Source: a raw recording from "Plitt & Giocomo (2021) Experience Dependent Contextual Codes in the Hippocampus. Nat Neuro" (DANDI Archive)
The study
The authors image hippocampal CA1 while head-fixed mice run virtual linear tracks whose appearance blends between two extremes (morph 0 and 1), and ask how prior experience shapes the coding of position and context. Rare-morph mice trained largely on the extremes; frequent-morph mice saw all morphs equally often.

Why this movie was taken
It is one of many sessions collected to compare these groups; nobody chose it for what it shows. Awake male rare-morph mouse R1 (CaMKII-cre), two-photon imaging of the CA1 pyramidal layer through a cannula. Excitatory neurons express GCaMP6f (brighter as calcium rises with firing). Left: fluorescence. Right: rise above each pixel's clip median, divided by local noise; active cells are bright spots, fine speckle is noise. Laps: 33 (morph 1) to 1.2 s; 34, 35 and 36 (all morph 0) at 2.8-18.4, 20.1-33.4 and 35.1 s to past the end. Rewards: 11.8, 26.0, 40.2 s; the mouse slows or stops around them. Licking: 9.6-15.0, 24.0-25.0, 26.0-30.1, 40.2-43.6 s. 140 frames over 44.95 s, about 0.32 s apart, each averaging 5 raw frames, then aligned and smoothed in time, so fast events blur. Bleaching uncorrected; scale not recorded.

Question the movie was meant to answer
Which cells become active, when, and does their activity relate to track position, lap, running or reward?

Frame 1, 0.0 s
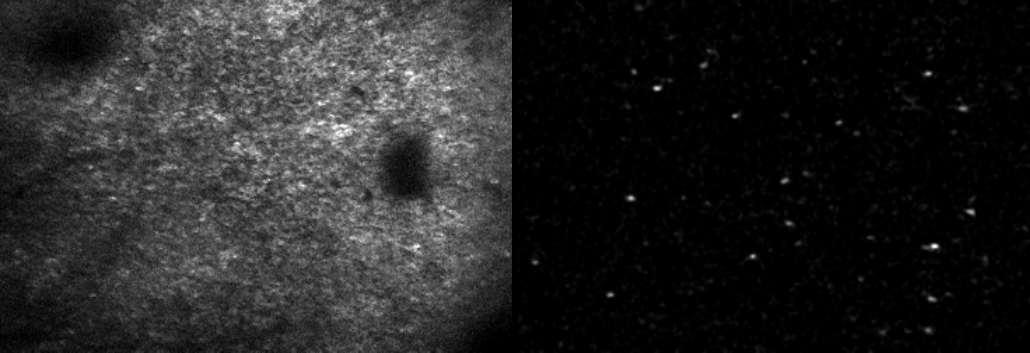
This is a sheet of densely packed CA1 pyramidal cell bodies, the output neurons of the hippocampus, in an awake mouse running a virtual track. When one of them fires, calcium enters through voltage-gated channels and binds GCaMP6f, so its soma brightens quickly and fades over roughly a second, outlasting the spikes. The dark gaps in the labelled tissue, one large and sharp-edged, are probably blood vessels, which contain no indicator. In CA1 generally, many pyramidal cells are place cells: each fires in a limited stretch of track and stays nearly silent elsewhere, through inputs from CA3 and entorhinal cortex and strong local inhibition. Changing the scene can recruit a different set, called remapping. The clip offers a test of both, with the end of one morph 1 lap followed by morph 0 laps.

The mouse is now finishing lap 33, and the population is sparsely active: around fifteen to twenty somata stand clearly above their own baselines, scattered among many quiet neighbours rather than clustered. That fits place coding, in which adjacent cells need not share fields. These cells may prefer the track end or the morph 1 context, but one frame cannot separate these from running or chance firing, and some calcium may remain from earlier spikes.

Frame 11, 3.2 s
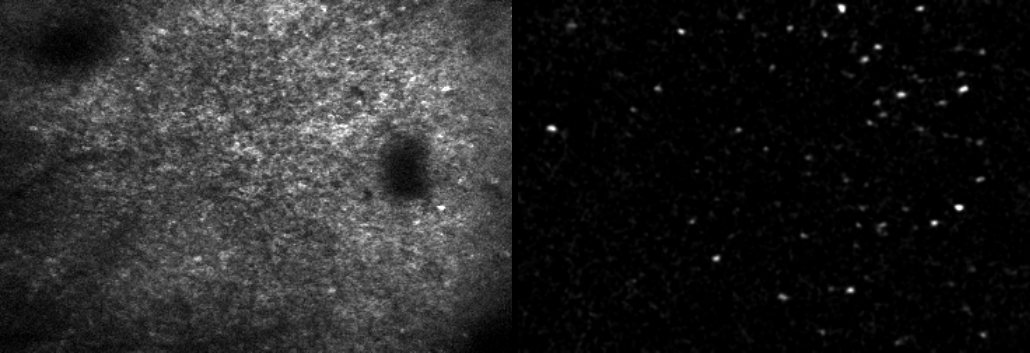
The active set turned over almost completely as the mouse finished lap 33, crossed the gap between laps and entered lap 34 (morph 0). The somata active at the end of lap 33 fade at different times, most within about a second, consistent with brief bursts followed by calcium clearance and GCaMP6f decay. During the gap CA1 does not fall silent: a few cells fire strongly, notably one beside the large vessel that is bright at 2.3 and 2.6 s and gone by 3.2 s.

Just after lap 34 begins, a different and somewhat larger group is active, including several cells close together on the far side of the vessel, though the rest are scattered.

A handover this quick fits cells tuned to the track end, the gap and the track start. It is not yet evidence of remapping, because position and morph changed together, and running speed may have too. The starts of laps 35 and 36, also morph 0, will show whether these start cells return.

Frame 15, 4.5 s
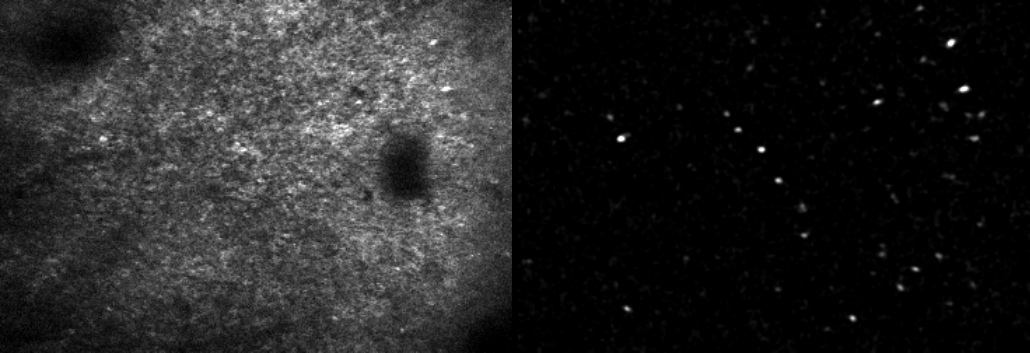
Different CA1 cells are taking over one after another as the mouse enters lap 34, rather than one start group switching off together. The cell just below the large vessel and the one at the far edge of the field, both bright at 3.2 s, are gone or nearly gone by 3.9 s. Another cell below the vessel fires strongly from 3.6 to 4.2 s and is dim by 4.5 s, while others brighten only from 4.2 s. This staggering is what successive, overlapping place fields would produce as the mouse runs from about 30 to 125 cm along the track, though this is a single pass.

The close group near the vessel breaks up cell by cell: one fades as its neighbour rises at 3.9 s, while another stays bright throughout, probably from repeated spiking in a broader field. Nearness therefore does not impose shared timing.

Several cells in a diagonal row also become active, but a cell near its lower end fired before those in the middle, so this is not a simple wave of activity along the row.

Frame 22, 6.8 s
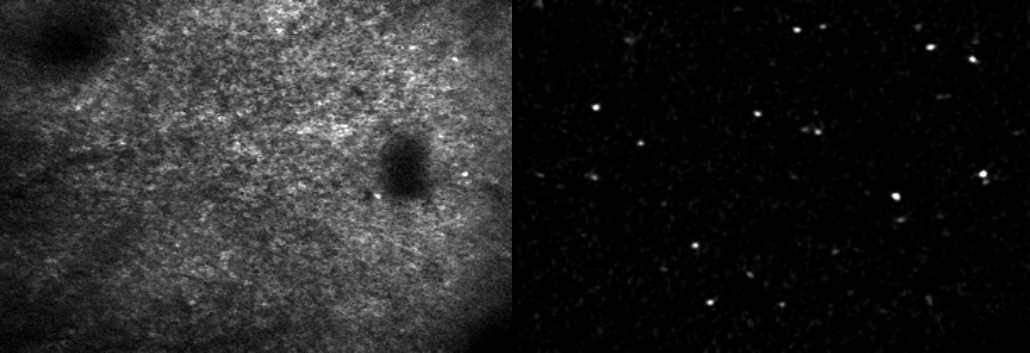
CA1 has replaced its active set again as the mouse moves further into lap 34. The cells active at 4.5 s, including the diagonal row, mostly fade by 5.2 s, leaving little strong activity, and a new scattered group builds from 5.8 s. The mouse runs at roughly 60 cm/s through the lull, so slowing does not explain it; this stretch, around 150-190 cm, may simply hold few fields among the imaged cells. The mouse slows to about 26 cm/s only as the new group builds, from about 210 cm on.

Response durations differ. A cell low in the field, below the large vessel, is bright at 5.8 and 6.1 s but gone by 6.8 s, while another low in the field stays active throughout. A cell on the vessel's far side brightens steadily from 5.8 to 6.8 s, probably from repeated spiking as the mouse crosses its field, whereas one at the vessel's lower edge rises within about 0.6 s.

Two neighbouring cells above the vessel brighten and fade together around 5 s, so nearby cells can share timing, perhaps by chance. Reward and licking are still seconds away, so neither directly drives this turnover.

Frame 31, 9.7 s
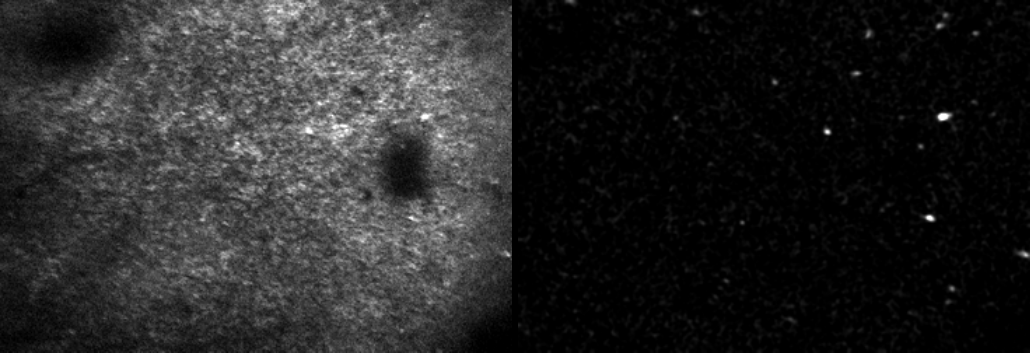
CA1 passes through another lull and then recruits a new set just as licking begins at 9.6 s. The cell at the vessel's lower edge is gone by 7.8 s and the one on its far side by 8.4 s. At 8.4 and 8.7 s a few cells away from the vessel stand out, and by 9.1 s only two remain prominent. By 9.7 s several others have brightened near the vessel, the strongest above it, elongated enough to be two touching somata.

These cells may have fields on the approach to reward, or follow slowing or licking. Reward is delivered only at 11.8 s, so it cannot trigger them, though expectation could. Whether they return before the next reward will help separate these readings.

Activity is not a strict one-time sequence: one cell low in the field and another far from the vessel dim at different times, then brighten again, probably from renewed spiking. Above the vessel, one cell fades as its immediate neighbour peaks at 7.1 s, again showing that neighbours can fire apart.

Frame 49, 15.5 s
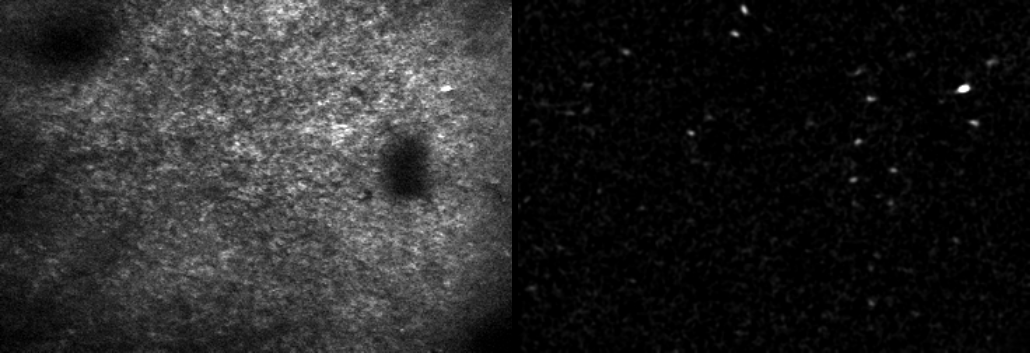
CA1 activity rises once more on the approach to reward, then becomes very sparse around it. At 10.3 s about sixteen scattered somata are active, including one at the field edge that flares near 10 s; this is a local rise, weaker than the burst at lap start. By 11.6 s, just before reward at 11.8 s (334 cm), nearly all have faded. Reward therefore cannot have caused the drop, and since licking continues to 15.0 s, licking alone does not sustain these cells. The mouse slows to about 8 cm/s and then stands near 333 cm, so stopping probably does much of it: in other recordings, place-cell firing weakens when animals stop.

During licking, only a couple of cells stand out. One beside the vessel is bright at 12.6 s, dim at 13.6 s and bright again at 14.6 s, suggesting separate bursts; another, between vessel and field edge, is bright at 12.6 and 13.6 s. They might be reward-site or reward-related cells.

From 14.9 s, as licking ends and the mouse begins to move off, a larger, mostly different group joins. Its strongest member, above the vessel on its far side, is a cell that also fired early in this lap, near 120 cm. It may have a second field, or an early-track cell may have been reactivated at rest, as happens in sharp-wave ripples; calcium imaging alone cannot decide.

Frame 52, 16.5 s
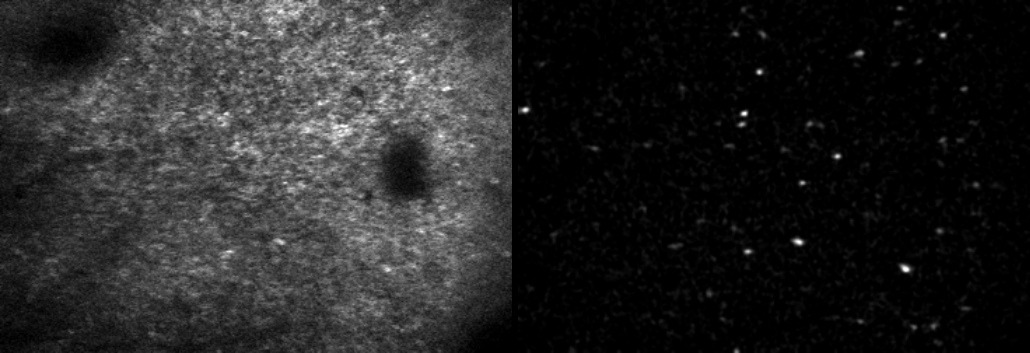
CA1 hands activity from the post-licking group to a new set within about a second, as the mouse approaches the end of lap 34. The 15.5 s cells do not fade together. Several weaker ones near the vessel decline by 16.2 s, while the strongest, above the vessel on its far side, stays bright until 16.2 s and is dim by 16.5 s. A cell near the field edge peaks only at 15.8 s and is faint by 16.5 s.

Recruitment is staggered too: one cell away from the vessel rises from 15.8 s and is bright by 16.2 s, whereas two cells low in the field go from faint at 16.2 s to strong at 16.5 s.

This sequence, much longer than the roughly 0.1 s of a typical sharp-wave ripple, accompanies a return to running: the mouse passes 352 cm at 16.0 s and accelerates to about 45 cm/s. Successive late-track place fields are therefore the likelier cause, though a ripple at the start of the 15.5 s group is not excluded. Later laps must test whether these cells are tied to place.

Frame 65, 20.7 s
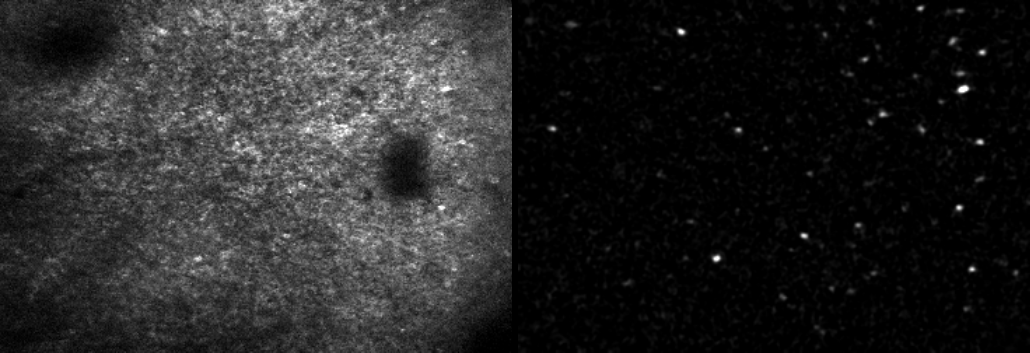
CA1 works through the last cells of lap 34, thins out in the gap between laps, then recruits a broad group as lap 35 (again morph 0) begins. The two strong cells low in the field stay bright to 17.1 s and are gone by 17.8 s, while a cell at the vessel's upper edge rises to dominate. At 18.8 s, after the lap ends, another cell just below the vessel is brightest, and at 19.4 s a different cell well away from the vessel. The gap thus has few but distinct active cells.

By 20.7 s more than a dozen somata are active, many on the vessel's far side. These are largely the same individual cells that fired at the start of lap 34: about three quarters of the clearly active ones occupy the exact places of cells active over the same stretch of that lap. A start-of-track ensemble has therefore returned in the same context, as place coding predicts, although time since lap start and running are also similar on the two laps. One of these cells, beside the vessel, is already bright at 20.0 s, as it was just before and after the start of lap 34, so its field may straddle the lap boundary; temporal smoothing leaves its onset uncertain.

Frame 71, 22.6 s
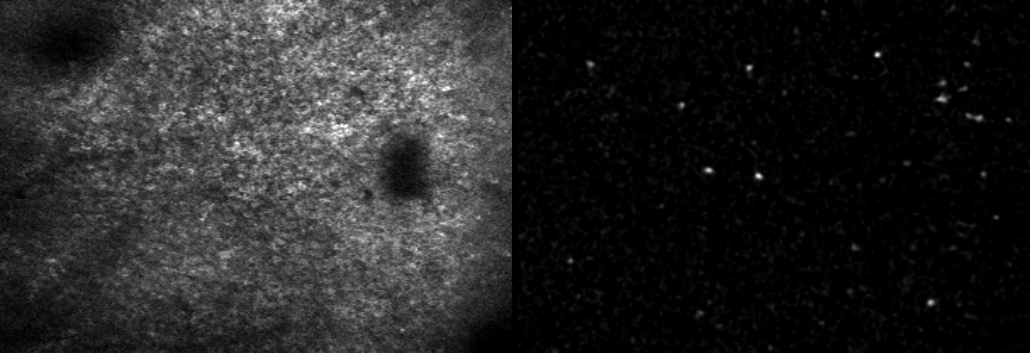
CA1 replays the lap 34 order almost cell for cell as the mouse moves into lap 35. At 21.3 s the diagonal row is active again, and the cell at its lower end was already bright at 20.7 s, before those in the middle, exactly as in lap 34. The row is made of the same somata, each peaking at nearly the same track position on both laps: about 75-80 cm for the lower-end cell and 120-130 cm for the middle ones. Nearly all cells clearly active at 21.3 s had fired in that stretch of lap 34. This is what stable place fields in one context look like. The mouse ran at similar speed on the two laps here, so elapsed time is not yet separated from place.

On the vessel's far side, one strong cell dims at 21.3 s, recovers from 21.7 to 22.3 s, then fades, so it probably fired two bursts rather than holding one slow transient. Two close cells nearby brighten together from 21.7 s, as they did in lap 34, while another neighbour is lost by 22.0 s. By 22.6 s new scattered cells lead, including two away from the vessel. Licking starts only at 24.0 s, so it does not explain this turnover.

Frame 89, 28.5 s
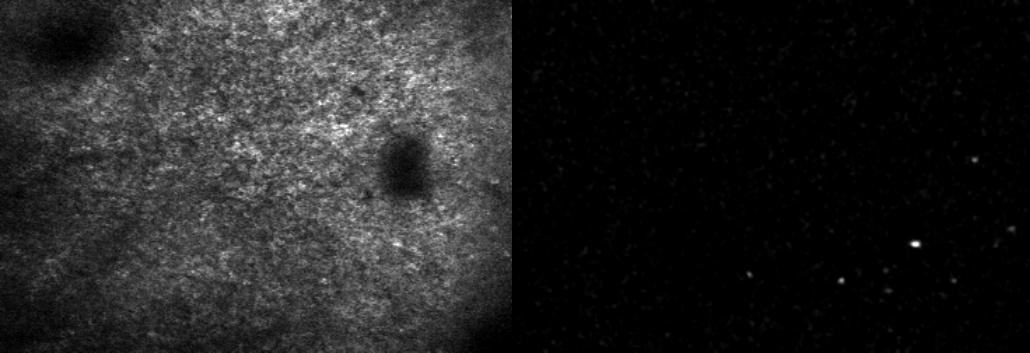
CA1 reaches the stretch near 280 cm with the same two cells as on the previous lap, then thins to a few cells while the mouse stands at reward. One low in the field is strong at 24.6 and 25.5 s; its neighbour rises before the 26.0 s reward (283 cm), peaks at about 26.2 s and outlasts it. In lap 34 these same two somata fired in the same order over the same stretch, before licking began and about 50 cm short of that lap's reward at 334 cm. Place therefore explains the handover better than reward or licking.

After reward, activity continues to turn over: another low cell stays bright to 27.5 s, one on the vessel's far side joins it, and by 28.5 s both are dim while a cell below the vessel dominates. Licking continues for most of this time without holding any one set active. The mouse is stationary from about 26 s, so stopping probably removes most place-driven firing, leaving a few cells with reward-zone or rest-related firing. They are mostly not the cells that stood out at the lap 34 reward; one of those returns, only weakly, at 26.5 s. Delivery by itself thus does not call up a common set here.

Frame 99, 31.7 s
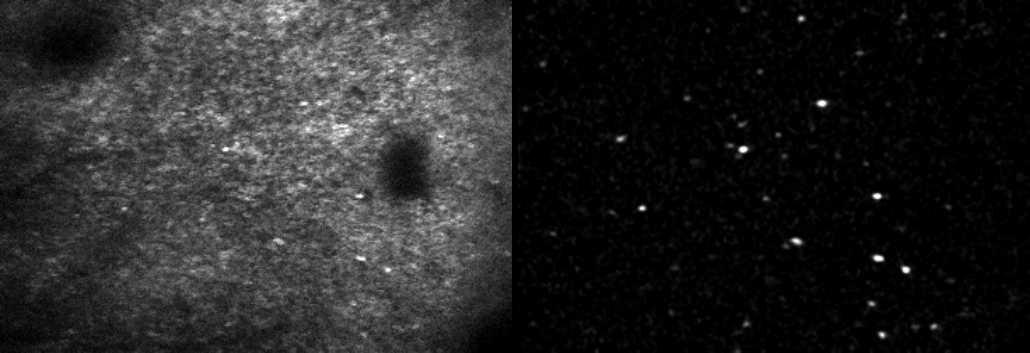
CA1 drops to its sparsest state of the lap late in licking, then recruits a broad new set in the 1.6 s after licking stops at 30.1 s. The cell that dominated below the vessel and a neighbour bright at 29.1-29.4 s are dark by 30.1 s, when one cell well away from the vessel stands nearly alone. That cell fired at the same place in lap 34: near 285-290 cm on both laps, though 5.9 s after the start of lap 34 and 10.0 s after the start of lap 35, and before licking then but late in licking now. Track position explains its firing better than elapsed time or licking. It fades as others join.

Recruitment is staggered. A cell beside the vessel rises from 30.7 s and stays bright, one low in the field peaks near 31.0 s and dims, and others are prominent only at 31.7 s, when about ten somata are strongly active. This spread is too slow for a single ripple, and it accompanies renewed running, from 287 cm at 30.0 s to 383 cm at 32.0 s, so late-track fields are the likely cause. The tissue texture also smears from 30.7 s, probably brain movement during locomotion. Only a few of these cells can yet be matched to the rebound in lap 34.

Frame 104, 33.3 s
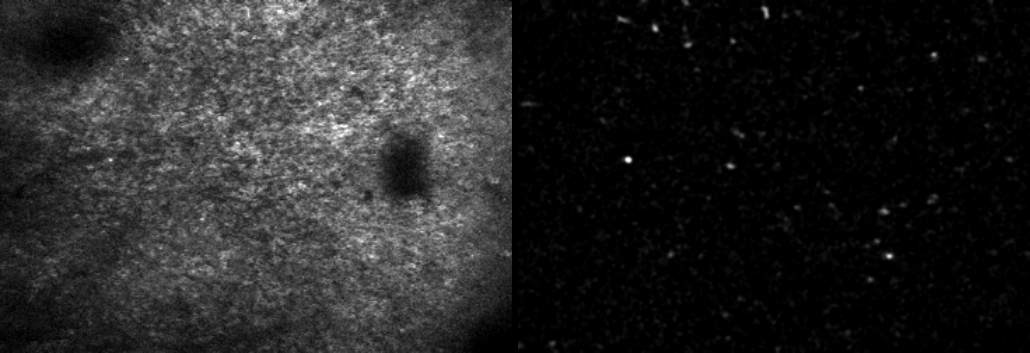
CA1 runs through the last cells of lap 35, largely the same ones that closed lap 34, and thins to one strong cell among weaker ones just before the lap ends at 33.4 s. Most of the 31.7 s group declines within about 0.6 s, but one cell below the vessel strengthens as the others fade, stays strong to 32.7 s and is much dimmer by 33.0 s. It peaked near 390 cm in lap 34 and near 400 cm here, so it has a repeatable late-track field.

Recruitment stays staggered and ordered. Two near neighbours above the vessel brighten by 32.0 s, one outlasting the other, as in lap 34, and the cell at the vessel's upper edge again follows them. One cell far from the vessel, faint at 32.7 s, leads by 33.0 s near 445 cm; it fired weakly at that position in lap 34, which makes it a track-end cell.

The end of lap 33, the morph 1 lap, looked different: of 27 cells clearly active there, only one or two fire at the ends of these morph 0 laps. With position matched, that favours separate maps for the two contexts, though morph 1 is sampled once and briefly. The delay after licking is similar in both morph 0 laps, but licking and reward are over, so neither directly drives these changes.

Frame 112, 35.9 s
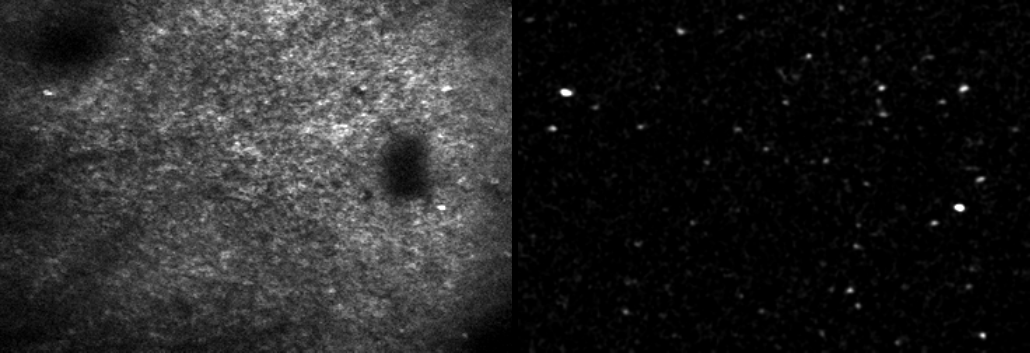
CA1 hands over from the track-end cells to a few gap cells, then to the start ensemble as lap 36 (again morph 0) begins. The track-end cell is faint by 33.6 s, consistent with a brief burst, while a cell below the vessel holds its signal slightly longer. By 34.3 s, in the gap, one cell low in the field dominates; it stays bright to 34.9 s but is gone by 35.6 s. It was also active, more weakly, in the previous gap, and about half of the cells in this gap were active in that one. CA1 thus has a repeatable sequence off the track too.

The start group assembles in steps. The cell beside the vessel's lower far edge is faint at 34.6 s, clear at 34.9 s and very strong after the lap starts at 35.1 s, as it was around the starts of laps 34 and 35. At 35.6-35.9 s more than half of the clearly active cells are ones that fired over the same first 40 cm of lap 34, so the start ensemble has recurred a third time. An exception is a distant cell near the opposite field edge, strong from 35.6 s, which was silent at both earlier starts.

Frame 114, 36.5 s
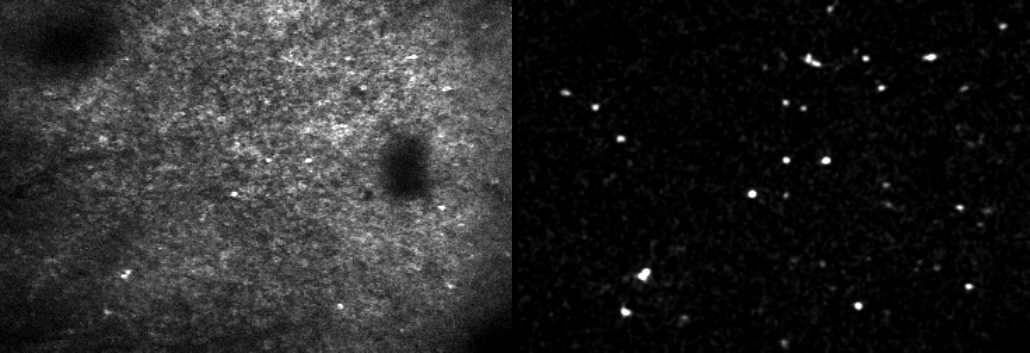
CA1 abandons the sequence it followed in laps 34 and 35. Up to 35.9 s the familiar start ensemble was running, but by 36.2-36.5 s, at about 55-70 cm along the track, most of the strong cells are ones that did not fire here on either earlier lap. Of 25 clearly active at 36.5 s, only about three belong to the earlier morph 0 pattern; in lap 35 nearly all had matched at this stage. The diagonal row of those laps does not return: the cell at its lower end and those at its upper end stay dark or nearly so. One distant cell from the old sequence does brighten, at 36.5 s. The tissue is in register and the start cells had just recurred, so these are other cells, not a shifted view.

This abrupt, nearly complete exchange is what a switch between hippocampal maps looks like. The lap is labelled morph 0, so either the visible scene differs in a way the label does not show, or the network has moved to another stored map. Reviewed morph experiments include abrupt, coherent switches of this kind [PMC5758554].

The distant start cell stays bright to 36.2 s and fades by 36.5 s, while one neighbour brightens at 36.2 s and another at 36.5 s. Two touching spots low in the field strengthen together, probably adjacent somata or one cell with its proximal dendrite. Reward and licking are almost 4 s away.

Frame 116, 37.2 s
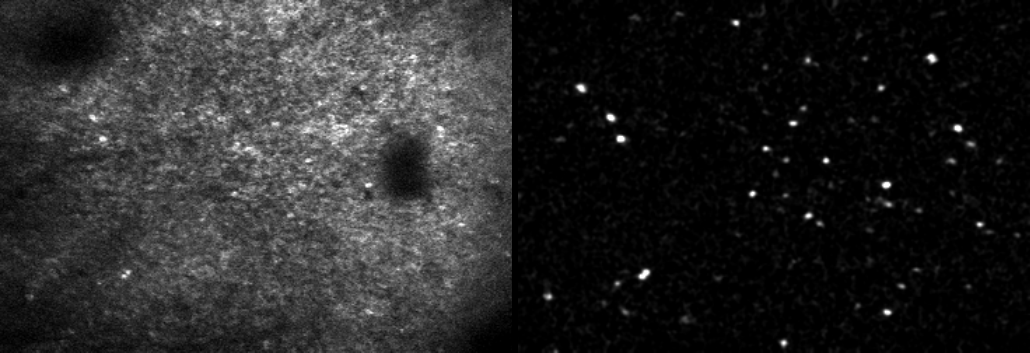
CA1 keeps recruiting cells from outside the earlier morph 0 sequence, and the population becomes the most active it has been in the clip: about thirty somata are clearly active at 36.9-37.2 s, at roughly 90-105 cm. The mouse runs at about 50 cm/s, slower than on this stretch of laps 34 and 35, so faster running does not explain it. A new map with more fields here, or higher excitability after the switch, could. Cells still hand over one by one. One low in the field is already weaker at 36.9 s and several in the middle dim mainly by 37.2 s, while the touching pair, though fading, is still active.

Two close cells beside the vessel, faint at 36.5 s, rise together by 36.9 s; one then stays bright while the other dims, so the first probably keeps spiking. A cell on the vessel's far side also brightens and holds.

Well away from the vessel, two cells fade by 36.9 s, and two different near neighbours light up at 37.2 s beside one that stays active throughout. That persistent cell is one of the few carried over from laps 34 and 35, where it fired near 125 cm. Reward and licking remain about 3 s away.

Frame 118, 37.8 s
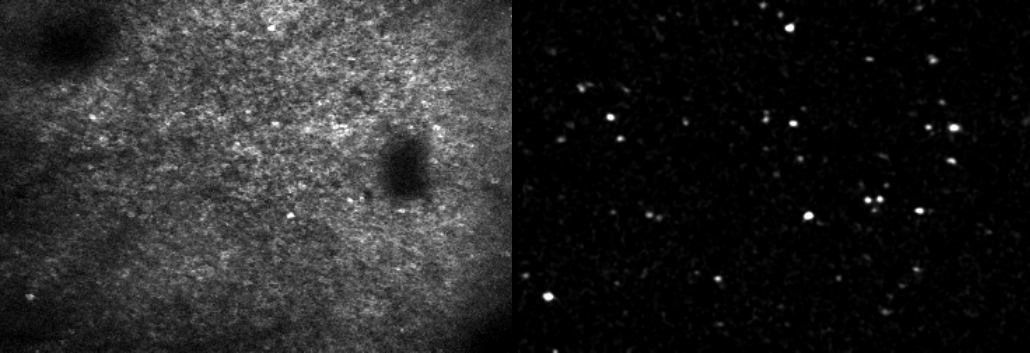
CA1 recruits another scattered set 2.4-2.7 s into lap 36, at about 120-140 cm, while earlier cells drop out at different rates. The cell beside the vessel, strong at 37.2 s, weakens by 37.5 s and is nearly dark at 37.8 s, as two close neighbours just below it rise together and hold. Adjacent somata therefore show both behaviours here: shared timing, perhaps from overlapping fields, and a handover.

Cells below the vessel and far out near the field's edge also jump by 37.5 s and stay bright, probably through continued spiking, while one well above the vessel is strongest only at 37.8 s. Two touching cells far from the vessel nearly vanish within 0.3 s, as expected after brief bursts; others fade more slowly.

At this position in laps 34 and 35 fewer cells were active and nearly all were different ones: of about 28 strong cells now, no more than five had fired nearby on either lap. The departure from the earlier morph 0 map is thus sustained over tens of centimetres and is not a brief intrusion. Reward and licking remain over 2 s away, so they do not drive it directly.

